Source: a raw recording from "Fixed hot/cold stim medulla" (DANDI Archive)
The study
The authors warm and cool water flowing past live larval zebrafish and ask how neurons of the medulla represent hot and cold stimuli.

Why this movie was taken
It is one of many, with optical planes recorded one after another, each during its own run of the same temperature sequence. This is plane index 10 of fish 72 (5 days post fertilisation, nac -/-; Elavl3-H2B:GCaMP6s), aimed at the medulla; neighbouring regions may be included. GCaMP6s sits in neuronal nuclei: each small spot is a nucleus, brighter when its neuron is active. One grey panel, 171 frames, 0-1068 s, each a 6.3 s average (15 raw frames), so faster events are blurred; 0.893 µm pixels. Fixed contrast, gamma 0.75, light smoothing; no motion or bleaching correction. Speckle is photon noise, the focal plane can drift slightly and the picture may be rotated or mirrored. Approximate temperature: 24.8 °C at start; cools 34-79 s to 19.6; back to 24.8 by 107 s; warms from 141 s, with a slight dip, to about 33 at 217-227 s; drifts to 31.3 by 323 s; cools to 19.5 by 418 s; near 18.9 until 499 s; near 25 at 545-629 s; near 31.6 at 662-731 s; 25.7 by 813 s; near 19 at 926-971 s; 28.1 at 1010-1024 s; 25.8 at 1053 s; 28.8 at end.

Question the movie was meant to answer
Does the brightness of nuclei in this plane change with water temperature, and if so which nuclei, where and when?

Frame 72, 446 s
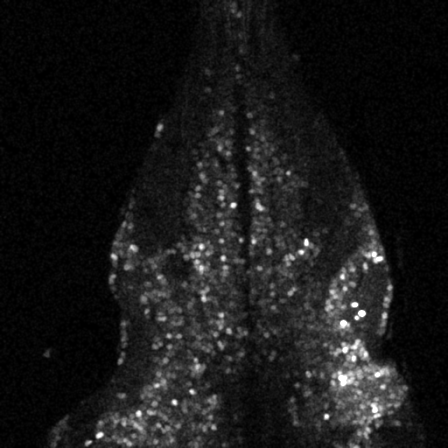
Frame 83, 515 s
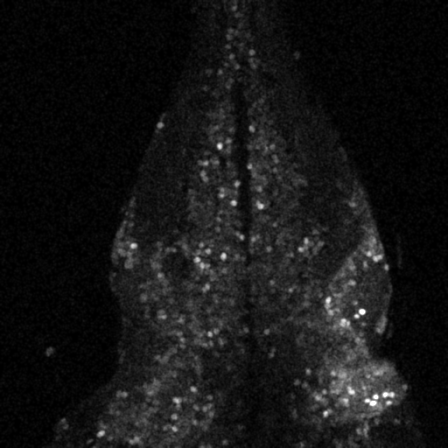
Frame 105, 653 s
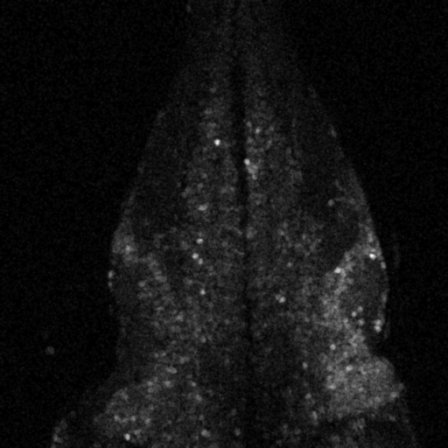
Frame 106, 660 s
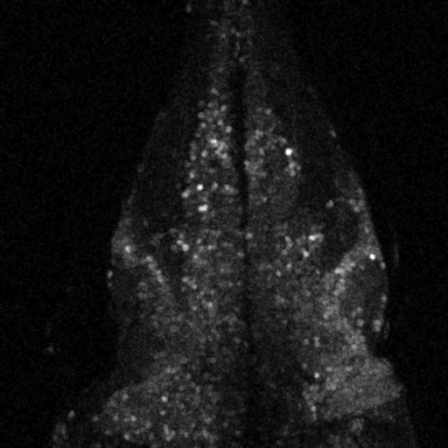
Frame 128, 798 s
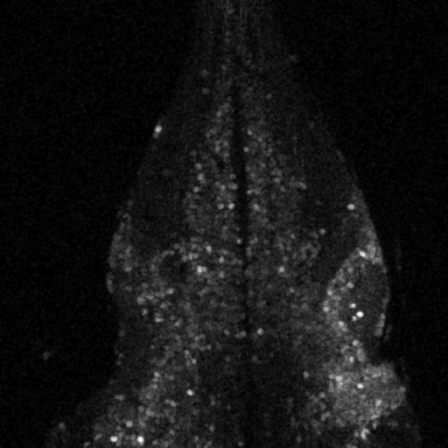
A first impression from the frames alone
All-at-once, one-sided heat burst late in warming that collapses in sustained heat. Seen: within one 6 s average a dense set of nuclei lights at 214 s and again at 660 s, largely the same cells, two to three times stronger in one column. The set is mostly dim within tens of seconds although the water stays hot. It was absent at about 30 °C in the first warming (163-170 s), during the 31-32 °C hold, and in the final warming to about 28-29 °C. Sliding between frames 105 and 106 is only about 0.5 µm, so refocusing is a poor explanation. Inference: this looks like a threshold event, perhaps accumulated heat input triggering a lateralised premotor command or a turn, rather than graded heat coding. A tilted plane could produce the asymmetry.

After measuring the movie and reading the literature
Brief synchronised hindbrain bursts late in warming
In one larval zebrafish a repeatable group of hindbrain nuclei lit up together for a few seconds near the end of 6 of 8 warmings past about 31 °C, with partial repeats at other times, mostly during milder warming; whether the cause is a swim attempt or the temperature itself was not tested.

What cannot be said comes first. There is no tail record, so a motor cause is untested; the tilt test was inconclusive; and the finding rests on one fish, with no comparable burst at 214 s in 0 of 2 others, imaged at different planes.

The burst itself is real. Within one 6.3 s frame 77 of 599 nuclei brighten at 214 s and 54 at 660 s; 43 are shared, where about 7 are expected. A set fixed at either event recurs in this run only at the other. Refocusing is a poor explanation: 12 frames with matched displacement lack the signal and local shifts are at most 0.4 px. Averaging could hide a staggered onset inside 6.3 s, but could not make the same cells recur.

In the three other planes opened of this fish the first heat peak also brings a burst, and plane 5 repeats it at 660 s: 6 of 8 warmings past 31 °C. Planes 11 and 15 miss at 660 s. Sets fixed at the first peak partly recur 7 times: twice at 660 s, four times while cold water rewarms through about 22-25 °C, and once at 314 s as slow cooling begins. Six of 7 therefore fall in warming, but a fixed heat threshold does not fit. Burst without heat was one of the first reader's refuting conditions; it is met in other planes, with partial overlap, and not in plane 10.

Cause is inferred. Bout-related activity made likely by warming is my leading reading (about 50%), because the events are brief, jittered and sometimes missed. Sensory coding of warming is close behind (about 40%), because 6 of 7 recurrences fall in warming and plane 10 shows none elsewhere. Displacement at the burst frames was mixed. The dimming in sustained heat would fit a short discharge and slow indicator decay, without adaptation. Half of the shared nuclei (22 of 43) also respond in deep cooling, less often than other nuclei (330 of 556).

The one-sidedness is seen: 34/100 left against 8/88 right midline nuclei at 214 s, 24/100 against 6/88 at 660 s, with cooling jumps balanced; at 660 s the mean difference alone is not significant. Plane 11 shares the side and plane 5 is symmetric. A single tilted plane could produce this and is likelier than a turn command.

The nearest paper opened reports medial hindbrain neurons locked to locomotor bouts under visual drive. No source paper could be read. What is left as new is one set's recurrence at the end of warming, in one fish: modest until tail movement is recorded.

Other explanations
(1) Sensory neurons for warming, or for temperature plus rate: about 40%. For: 6 of 8 hot warmings, 6 of 7 partial recurrences in warming, none in the plane 10 hot hold. Against: 2 of 8 misses at 31.3-31.5 °C; no plane 10 burst in the first warming to 30 °C or the last to 28-29 °C; 1 recurrence at 314 s; a fixed 31 °C threshold cannot give the four recurrences at 22-25 °C. (2) Accumulated heat: about 5%; four recurrences follow cold. (3) Refocus or movement: about 5%; displacement-matched frames and local shifts speak against it, but acceleration was high at plane 10 frame 106 and plane 5 frame 35 (97th, 98th percentile), so a bout jolt is not excluded as an accompaniment. Asymmetry, separately: (a) tilted plane cutting a depth-limited population, about 65%: visibly asymmetric field, plane 5 symmetric (36/36 and 33/41 hits); against, cooling jumps are balanced, and the direct tilt test was inconclusive. (b) true lateral command, about 30%: same side in 3 of 3 bursts in planes 10 and 11.

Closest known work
Nearest opened: PMC6134141 (passages), a medial hindbrain stripe active and locked to locomotor bouts in restrained larvae. Same: near-midline hindbrain activity in brief events. Differs: visual drive, tail recorded, cells identified as glycinergic engrailed1b+, no temperature. Left as new: recurrence of one set at the end of warming, in one fish. PMC3674334 (passages): left/right segregated hindbrain activity in fictive optomotor behaviour; visual, with motor record. PMC7618495 (passages): side-biased reticulospinal activity in turns and partly in forward swims; no thermal stimulus in the passages seen. PMC10545542 (abstract only): MLR stimulation recruits V2a reticulospinal neurons. Whole-brain heat imaging by Haesemeyer and colleagues is recalled only and was not found.

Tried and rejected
Rejected: refocus; duplicate frames or saturation; heat-exclusive membership (22 of 43 also cold-active, but this is below the 330 of 556 of other nuclei). Inconclusive: tilt by matching the mirrored right half of plane 10 to other planes (0.40-0.70); blur (0.137 and 0.142 in burst frames against 0.137-0.155 in neighbours, frame 36 0.177, a check, no positive control); displacement steps. Plane 10 jump at 459 s does not reuse the set (7 of 77, 7.2 expected). Fish 94 at 660 s looked one-sided but the mean difference was not significant. Not testable: raw-rate onset order, tail movement. Averaging 15 raw frames could make a staggered sequence look simultaneous within 6.3 s; it could not create the repeated cell identity. One fixed contrast and a single plane cannot create the recurrence, but a single tilted plane could create the asymmetry.

